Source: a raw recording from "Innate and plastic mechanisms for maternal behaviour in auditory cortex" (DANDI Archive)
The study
Isolated mouse pups emit ultrasonic distress calls, and virgin females can learn to retrieve pups while co-housed with a mother and litter. The authors imaged calcium in excitatory or inhibitory auditory cortex neurons of female mice during pure tones, recorded pup calls and tempo-morphed calls, to ask how much call sensitivity is innate and how experience and oxytocin shape it.

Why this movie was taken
It is one of many recordings in the collection, not selected for its content, and may be uneventful. It shows left auditory cortex in vivo in mouse EV105 (C57BL/6), a pup-experienced, co-housed virgin. Two-photon imaging of a calcium indicator (type not stated) in inhibitory neurons; cells brighten as calcium rises with firing. Prototypical calls, with the most common interval between syllables, were played; the session label suggests calls 71b, j5b and 61f. Sound times are not stored. One grey panel, 232 frames about 0.256 s apart, 0-59.14 s from clip start, excerpted from raw frames 807-1040 of 1220. Three-frame running mean (0.8 s), light smoothing, fixed contrast, gamma 0.7. No motion or bleaching correction; shifts or focus changes can alter brightness. Scale unknown; the picture may be rotated or mirrored.

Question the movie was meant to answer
Do inhibitory neurons in the auditory cortex of an experienced virgin change in brightness while prototypical pup calls are played, and if so which cells and when?

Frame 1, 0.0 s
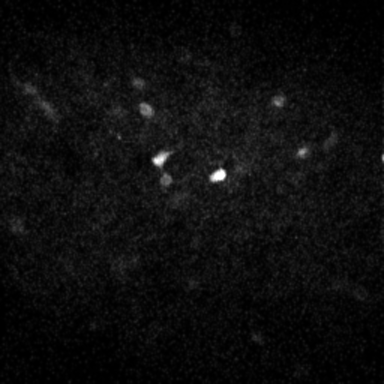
Inhibitory neurons in auditory cortex release GABA onto nearby excitatory cells and onto one another, and so limit when, and how strongly, the local circuit answers sound. They are a minority of cortical neurons, which fits the few labelled somata scattered here across a dark field of unlabelled cells and neuropil. When such a neuron spikes, voltage-gated channels admit calcium, the indicator brightens within a fraction of a second, and the signal then fades over roughly a second as calcium is cleared. Ongoing activity and arousal also drive these cells, so a brightening need not mean a call was heard. The experiment asks whether prototypical pup calls recruit them in a female that has lived with pups.

At this moment an oval soma is bright enough to saturate, and its neighbour, whose cell body tapers into a process that is probably a proximal dendrite, is nearly as bright. Both may be firing, but high indicator expression or high resting calcium would look the same in one frame. A round soma beside the tapering cell is dim, and another shows a ring around a darker centre, as expected when indicator stays out of the nucleus. These cells are probably near rest; only later changes can show who responds.

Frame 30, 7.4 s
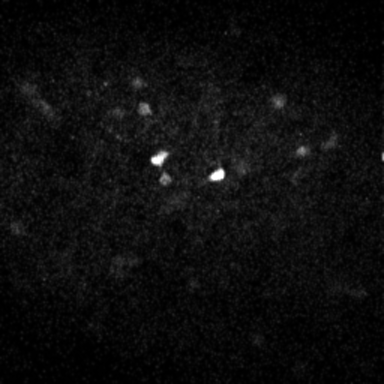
The inhibitory neurons already waver together, and none gives a clear calcium transient, the fast rise and roughly one-second fade expected after a burst. The tapering neuron brightens to saturation within half a second, then dips near 2.0, 3.8, 5.4 and 6.9 s, losing about a quarter to two-fifths of its signal each time and recovering within about a second. Repeated bursts separated by calcium clearance could give such a train of peaks.

A small, repeated change in focal depth explains it better. The isolated soma dims at the same moments, while the faint soma beside the oval neuron and one end of the long, thin structure usually brighten, as cells above and below a moving plane would. Outlines change too: by 7.4 s the ringed soma has turned angular and the round soma has become kite-shaped with a darker centre. Living neurons do not reshape their cell bodies in seconds.

The oval neuron stays saturated throughout, so high expression or high resting calcium now looks likelier than one burst, though clipping could hide further rises.

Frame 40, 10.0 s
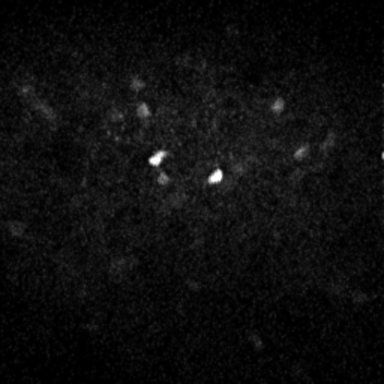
The inhibitory neurons again show no clear calcium transient, and the main change looks mechanical. The tapering neuron loses about half its signal through 8.7-9.2 s, then regains most of it by 10.0 s. Calcium clearance after firing, followed by renewed spiking, could produce such a dip. However, around 8.7 s the oval neuron's bright profile also shrinks, a faint soma beside it becomes more distinct, and a cell farther along on that side briefly looks larger and ring-like. Gains and losses together, with altered outlines, are what a brief shift of the tissue through the focal plane would give; breathing or a small movement of the animal could cause it, but neither is recorded here.

This strengthens the focal explanation for the tapering neuron's earlier dips, though it does not exclude some firing. The kite-shaped soma has lost its dark centre and is slightly dimmer, so the plane probably now cuts it away from the nucleus. None of these changes can be assigned to a call.

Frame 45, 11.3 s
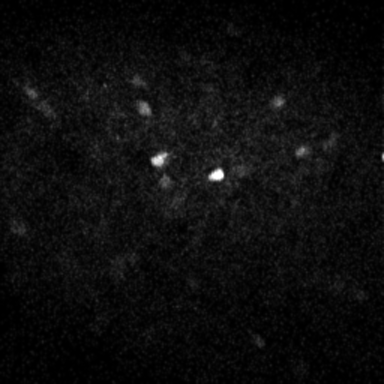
The labelled neurons again seem to be moving relative to the focal plane, and none shows a clear calcium rise. The tapering neuron stays near saturation until about 10.5 s, drops noticeably by 10.8 s and remains dimmer at 11.3 s. A fall alone could be calcium clearing after firing stops. However, its soma and process change outline over the same interval, and a small bright spot now stands out where they meet.

Other cells change with it: the kite-shaped soma fades and loses its sharp edges, the angular soma above the pair becomes a longer oval, and the still-saturated oval neuron looks flatter. A long, thin structure far to the side, perhaps a dendrite, becomes slightly more distinct. One movement of the tissue accounts for all of this more simply than separate changes in firing, though reduced firing in the tapering neuron could be hidden within it. A call response still cannot be identified.

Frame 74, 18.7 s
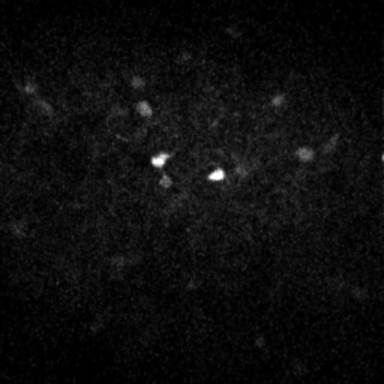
The inhibitory neurons still show no calcium rise that can be separated from tissue movement. The tapering neuron recovers by 11.8-12.5 s, then falls by more than half at 13.1-13.3 s, its deepest dip so far, and is back by 14.1 s. It dips again near 15.1 and 17.4 s and is near saturation at 16.6 and 18.7 s. Repeated bursts could raise it like this, but its outline changes with its brightness.

The 13.3 s dip is the most telling. As the tapering cell fades, a strand appears between it and the kite-shaped soma, the angular soma gains a tail, and the soma beyond the oval neuron becomes brighter by about two-fifths, all for well under a second. One shift in depth explains such opposite changes better than separate firing. The oval neuron stays saturated there but narrows and drops just below saturation at 17.4 s, so the plane has probably reached a different section then.

By 18.7 s a soma beyond the oval neuron looks broader and rounder. That soma could be gaining calcium, but its larger outline fits a fuller optical section better.

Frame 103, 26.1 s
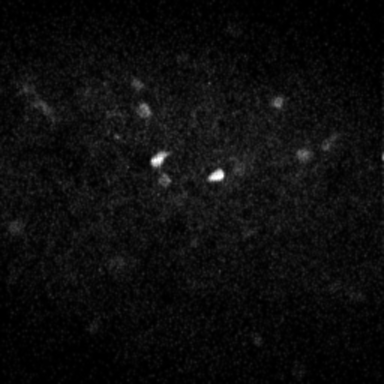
The inhibitory neurons now waver almost rhythmically, and still give no calcium rise that stands apart from brain movement. The tapering neuron dips near 20.0, 21.8, 23.3 and 25.1 s, losing two-fifths to a half of its signal about every 1.7 s. Rhythmic firing could do this. However, at 24.8 s the cell also looks rounder, with its process barely visible, while the oval neuron dims and turns triangular and the angular soma looks larger. By 26.1 s both bright cells have regained their elongated shapes, though not their full brightness.

The oval neuron takes part in these episodes too. It narrows and leaves full saturation at 21.2-21.8 s, just as the tapering cell is falling, again around 23 s, and again at 24.6 s. The two cells differ slightly in timing, as cells at different depths would. The soma beyond the oval cell shrinks near 22.3 s but is full again at 24.8 s, which fits a section that comes and goes.

At 26.1 s the kite-shaped and angular somata show darker centres, so the plane probably now crosses their indicator-poor nuclei. Weak call responses could still be hidden.

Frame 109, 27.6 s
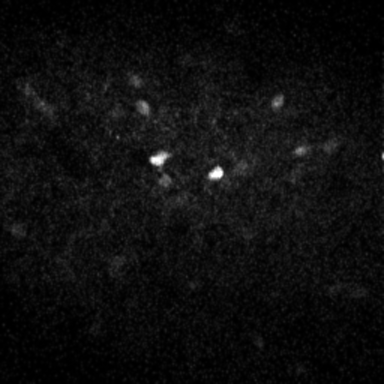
The inhibitory neurons go through another brief, reversible shift in depth, with no calcium transient that stands apart from it. The tapering neuron dims by 26.4 s, stays dimmer through 26.9 s, and is near saturation again from 27.1-27.6 s. While dim, its soma looks triangular and extends toward the kite-shaped cell, and a short stub remains on that side at 27.6 s. This is probably a second proximal process lying at a slightly different depth; the apparent bridge does not show that the two cells touch.

The rebound alone could be renewed firing, but its neighbours change too. The oval neuron dims with it, slipping just below saturation at 26.4 s, and returns blunter. The angular and kite-shaped somata lose their darker centres, so the plane probably now misses their nuclei, while the soma beyond the oval neuron shrinks to a flatter profile. The isolated soma on that side fades around 26.6 s, then returns brighter and more elongated, which a calcium rise alone would not explain.

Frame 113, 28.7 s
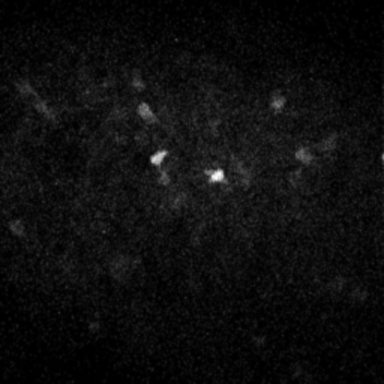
The inhibitory neurons hold nearly steady until 28.4 s, then change together within about one frame, which again points to brain movement rather than a calcium transient. By 28.7 s the tapering neuron has dropped out of saturation. Calcium clearance after firing could contribute, but would not reshape its neighbours.

In the same step, the oval neuron's bright core shrinks and short projections appear on opposite sides. The angular soma lengthens into a tail, while the soma beyond the oval cell becomes broader but fainter. The isolated soma dims and loses its edge. The projections and tail are probably proximal dendrites brought into the plane, although averaging across a sudden movement could also superimpose two positions.

The kite-shaped soma is fainter and narrower, and a thin strand still runs toward it from the tapering cell. That supports a process at this depth, but not a contact between the cells. No call response can be separated from the shift.

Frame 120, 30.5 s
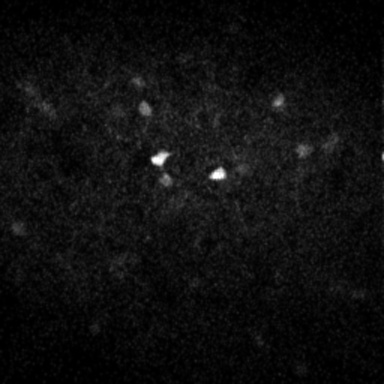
The inhibitory neurons finish the movement that began at 28.7 s and settle back, still without a separable calcium transient. The tapering neuron falls further and blurs through 28.9-29.2 s, to less than half its level before the step, regains part of it from 29.4 s, and saturates again only at 30.5 s. Renewed firing could add to that last rise, but the kite-shaped soma also regains a compact outline and brightness, and the strand between them fades.

The oval neuron keeps its side projection until 29.2 s and is compact by 29.4-29.7 s. That feature lasts only about as long as the averaging window, so one or two displaced frames could have produced it. The angular soma's tail and the tapering cell's strand are different: both also appeared at 13.3 s, in a similar-looking section, so they are more likely real proximal processes that come and go with depth.

The diffuse patch beside the oval neuron gathers into a small, faint soma by 30.2-30.5 s, probably as focus stabilises. It does not brighten as a responding cell should.

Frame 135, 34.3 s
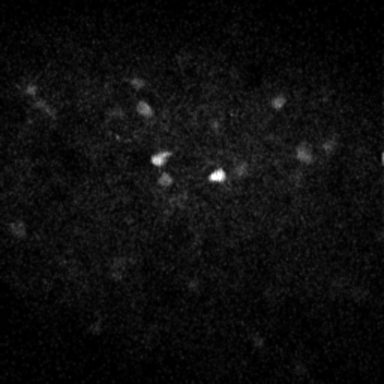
The inhibitory neurons dip twice, passing through two different tissue sections, again with no calcium transient that stands apart from movement. The tapering neuron stays saturated to 31.7 s, dims by about a third at 32.3-32.5 s, recovers by 33.0-33.8 s and dims again at 34.3-34.6 s. At both dim points the faint soma beside the oval neuron becomes clearer, and a compact spot, perhaps a cell body or a process cut across, appears at the end of the long, thin structure far to the side.

Inhibitory neurons can suppress one another, so opposite changes could in principle be real circuit activity. Here, though, the soma beyond the oval neuron is compact and bright at 32.3 s but broad and round at 34.3 s, and the tapering cell's process stands out more clearly as its soma fades. The isolated soma falls and rises with the tapering cell. Changing depth explains this pattern better than inhibition. The oval neuron remains largely saturated, so small responses in it would be hidden.

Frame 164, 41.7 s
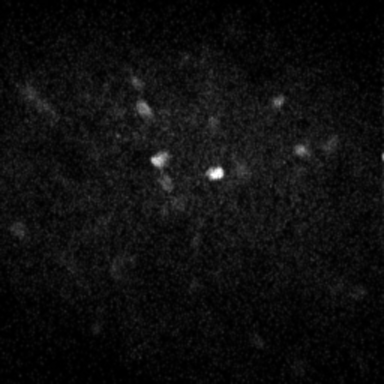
The inhibitory neurons keep shifting through this interval, and none shows a calcium rise separable from movement. The tapering neuron recovers to near saturation by 35.6 s, but then dips near 36.6, 38.4, 39.7 and 41.7 s, losing about half its signal at 38.4 and 39.7 s and recovering in between. Repeated firing with clearance could produce such a train, but the sections differ from one dip to the next. At 38.4 s the soma beyond the oval neuron is broad and lobed and the oval cell stays saturated; at 39.7 s that soma is compact, the oval cell narrows and dips just below saturation, and the kite-shaped soma is dimmer.

By 41.7 s the tapering neuron has broadened, its process indistinct, while the kite-shaped soma is fainter and stretched away from it and the oval neuron is blunter but still saturated. A strand again joins the tapering and kite-shaped cells, as near 28.7 s; its return modestly favours a real process over averaging alone.

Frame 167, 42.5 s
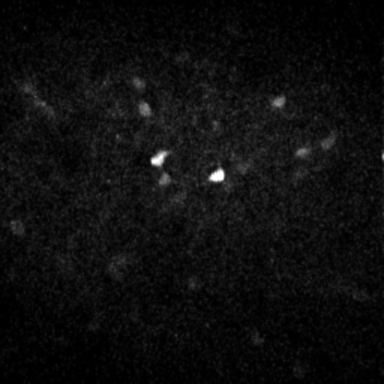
The inhibitory neurons slip back toward an earlier tissue section, and once more no calcium transient stands apart from that shift. The tapering neuron changes little to 42.0 s, then brightens to saturation by 42.5 s as its broad soma narrows and its process sharpens. The oval neuron's saturated area also grows, so joint firing is possible, but it changes from a blunt oval to a wedge.

The kite-shaped soma, an oval with a darker centre at 42.0 s, becomes compact and lies closer to the tapering cell, while the oval neuron's bright centre moves slightly the opposite way. Sideways sliding of the whole tissue would carry both cells together, so a changed depth through obliquely oriented cells fits better. The soma beyond the oval neuron dims and flattens. The isolated soma broadens and gains about half its signal, the largest rise here, but it has risen and fallen with the tapering cell since the first seconds.

The strand toward the kite-shaped cell largely fades by 42.5 s, as a fine process leaving the plane would. Any call-driven firing remains inseparable from movement.

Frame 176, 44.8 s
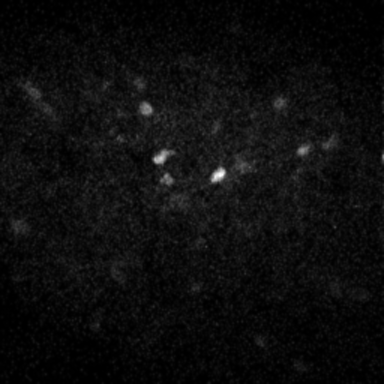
The inhibitory neurons drop into a section much like those at 39.7 and 21.5 s, and again no calcium transient stands apart from the movement. The tapering neuron dims by about a fifth around 43.0-43.5 s and recovers by 44.0 s. By 44.5 s both it and the oval neuron have largely fallen out of saturation, and at 44.8 s the tapering cell is down by nearly half.

A shared pause in firing could lower both as calcium clears, but the oval cell also narrows, the tapering cell's process lengthens into a hook, and the kite-shaped soma becomes lobed. Meanwhile the faint soma beside the oval neuron becomes clearer, the end of the long, thin structure brightens slightly without forming a compact spot, and the isolated soma becomes a dim ring, probably cut through its nucleus.

The angular soma grows rounder with almost no change in brightness, which fits a different section. A fine strand leaving the oval neuron at 44.5 s, probably a dendrite, nearly vanishes by 44.8 s.

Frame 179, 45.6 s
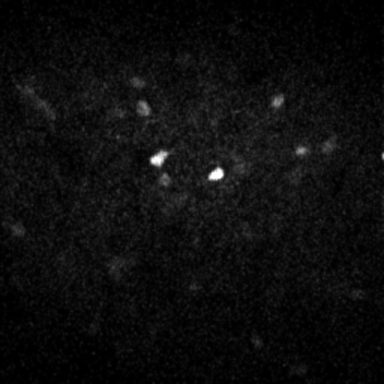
The inhibitory neurons leave the 44.8 s section, and their rebound still cannot be separated from movement. The oval neuron saturates fully again by 45.3 s and the tapering neuron is close behind by 45.6 s. Shared firing, for instance to a call, could raise both this fast. But all the cells also slide slightly in the same direction, direct evidence that the tissue moved, while the oval cell becomes a wedge and the tapering cell's hooked process shortens.

The isolated soma is the most tempting responder, since its signal nearly doubles within half a second and then holds. However, it turns from a dim ring into a filled, elongated profile. Calcium should mainly brighten the indicator-rich cytoplasm, so a plane moving off the nucleus fits better. The kite-shaped soma does the opposite, dimming around a darker centre, and the faint soma beside the oval neuron fades with the end of the long, thin structure. The averaging could have spread an abrupt shift over these frames.

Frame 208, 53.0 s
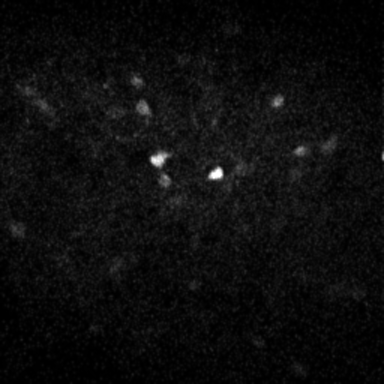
The inhibitory neurons keep moving in and out of section, and none shows a calcium transient that stands apart from this. The tapering neuron dips near 46.6, 47.9, 49.7-49.9 and 51.2-51.7 s, losing about a quarter to a third of its signal each time, and has largely recovered by 53.0 s. Reduced firing with calcium clearance, then renewed spiking, could produce this. However, the oval neuron narrows and nearly leaves saturation at 49.7-49.9 s, is broad by 50.4 s, and ends as a wedge, as a changing section would. Over the same second the isolated soma falls to almost its lowest level and then more than doubles, again in step with the bright cells rather than alone.

The kite-shaped soma ends brighter and better filled than at 45.6 s. It could be gaining calcium, but the angular soma changes too, showing a darker centre and a short tail by 53.0 s. That tail resembles the one at 28.7 s, which suits a real proximal dendrite. No call response can be identified.

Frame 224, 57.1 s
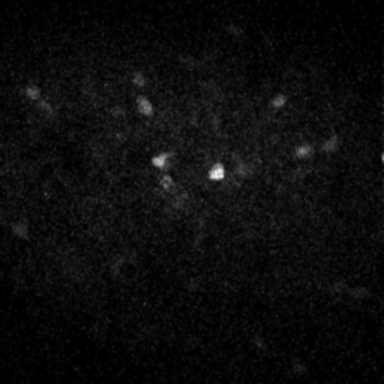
The kite-shaped neuron gives the slowest brightening so far, but still no separable calcium transient. From its level near 52 s it climbs by about half to a peak at 54.0-54.5 s, holds through a dip of the tapering neuron, and fades by 56.3 s. Sustained firing could do this. However, its profile enlarges as it brightens at 53.8 s, the faint soma beside the oval neuron and the soma beyond it peak at the same moment, and it was almost as bright between 1.5 and 7 s, so a slow change in depth is at least as likely.

The tapering neuron dips by about three-tenths near 53.8 and 55.6 s, recovers by 56.3 s, then dims again to 57.1 s as its soma shrinks and its hooked process lengthens. Less firing could lower its calcium, but would not lengthen the process. In the same step the kite-shaped soma becomes a small ring around a dark centre, probably cut through its nucleus, the angular soma becomes a longer oval, and a compact spot reappears on the long, thin structure, as at 34.3 s.

The oval neuron broadens, leaves saturation and looks mottled, perhaps because the plane grazes its indicator-poor nucleus. No call response can be identified.

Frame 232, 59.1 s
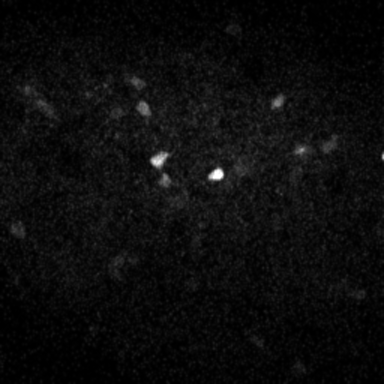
The inhibitory neurons return to a section like that before the 57.1 s shift, and the clip ends without a calcium transient that can be separated from tissue movement. The oval neuron saturates again by 57.3 s and stays so. A burst could raise calcium that fast, but its broad, mottled profile becomes a compact wedge in the same step, supporting a plane grazing its nucleus at 57.1 s.

The tapering neuron brightens by 57.9 s, loses about a quarter again at 58.1-58.6 s and ends as a broader wedge, its hooked process shortened. Meanwhile the kite-shaped soma's ring fills in, and the spot on the long, thin structure fades, as in earlier returns.

Over the whole minute the tapering neuron has dipped some 30 times, about every two seconds, with the isolated soma in step and the faint soma beside the oval neuron opposed. Movement in depth explains that better than firing, and no cell can be named as a call responder. This does not show that these neurons ignored the calls: sound times are missing, the oval neuron is mostly clipped, and movement could mask modest responses.

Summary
Inhibitory neurons release GABA onto excitatory cells and each other, shaping when and how strongly auditory cortex answers sound. When they spike, calcium enters, the indicator brightens quickly, and the signal fades as calcium is cleared. Here a sparse set of labelled somata differed widely in baseline: the oval neuron was saturated for most of the minute, the tapering neuron was often near saturation, and most others stayed dim.

No cell showed a calcium transient separable from tissue movement. The dominant event was a nearly rhythmic wavering: the tapering neuron dipped about 30 times, roughly every two seconds, losing a fifth to over a half of its signal, most deeply at 13.3 and 28.9 s. The isolated soma fell in step, while the faint soma beside the oval neuron usually rose. Outlines, dark nuclear centres and processes changed too, so the brain probably moved reversibly through the focal plane. Some sections returned, such as 13.3, 24.8, 28.9 and 38.4 s, or 21.5, 39.7 and 44.8 s. The bright pair also ended 13-19% dimmer, from slow drift or bleaching.

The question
The movie does not answer it. Several inhibitory neurons changed brightness, most clearly the tapering neuron, but none can be named a call responder. The same cells dipped at similar intervals in this mouse's pure-tone recording, so the wavering is not specific to calls. The clearer unclipped somata never exceeded about 1.5 times their median, whereas cells in two other mice of the collection rose two- to fourfold. The slowest candidate is the kite-shaped soma, which rose by about half around 52-54 s and faded by 56.3 s, but its outline changed and it was almost as bright in the first seconds. Sound times are missing, saturation hides rises in the oval neuron, and averaging blurs brief events. The neurons could have responded modestly, been suppressed, or ignored the calls.

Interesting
1. The oval and tapering neurons stayed much brighter than most neighbours. They could be a more active inhibitory subtype, but higher expression or a better-centred section is at least as likely (low confidence in activity). Unclipped raw data, a calcium-independent second label and later subtype staining would help separate these.

2. The wavering recurred about every two seconds. I am fairly confident the tissue moved, but not why: breathing, posture or small twitches are possible. In other mice, tones can trigger whisking with whole-body twitches (PMC13326863), so movement could mimic or mask call responses. Somata usually change rather little with depth shifts of a few microns (PMC7318612), so dips of a half imply a larger shift or some real change in calcium. Body video, respiration, sound times and a calcium-independent label would test this; fast volume imaging could correct depth.

3. A strand between the tapering neuron and the kite-shaped soma was clearest around 13.3, 26.9, 29 and 41.7 s. It is probably a proximal process (moderate confidence), but whether it touches that cell is unknown. Neocortical inhibitory neurons can form chemical and electrical synapses with each other (PMC4987578, layer 1). A motion-corrected stack could trace it; paired recording or electron microscopy could test a connection.

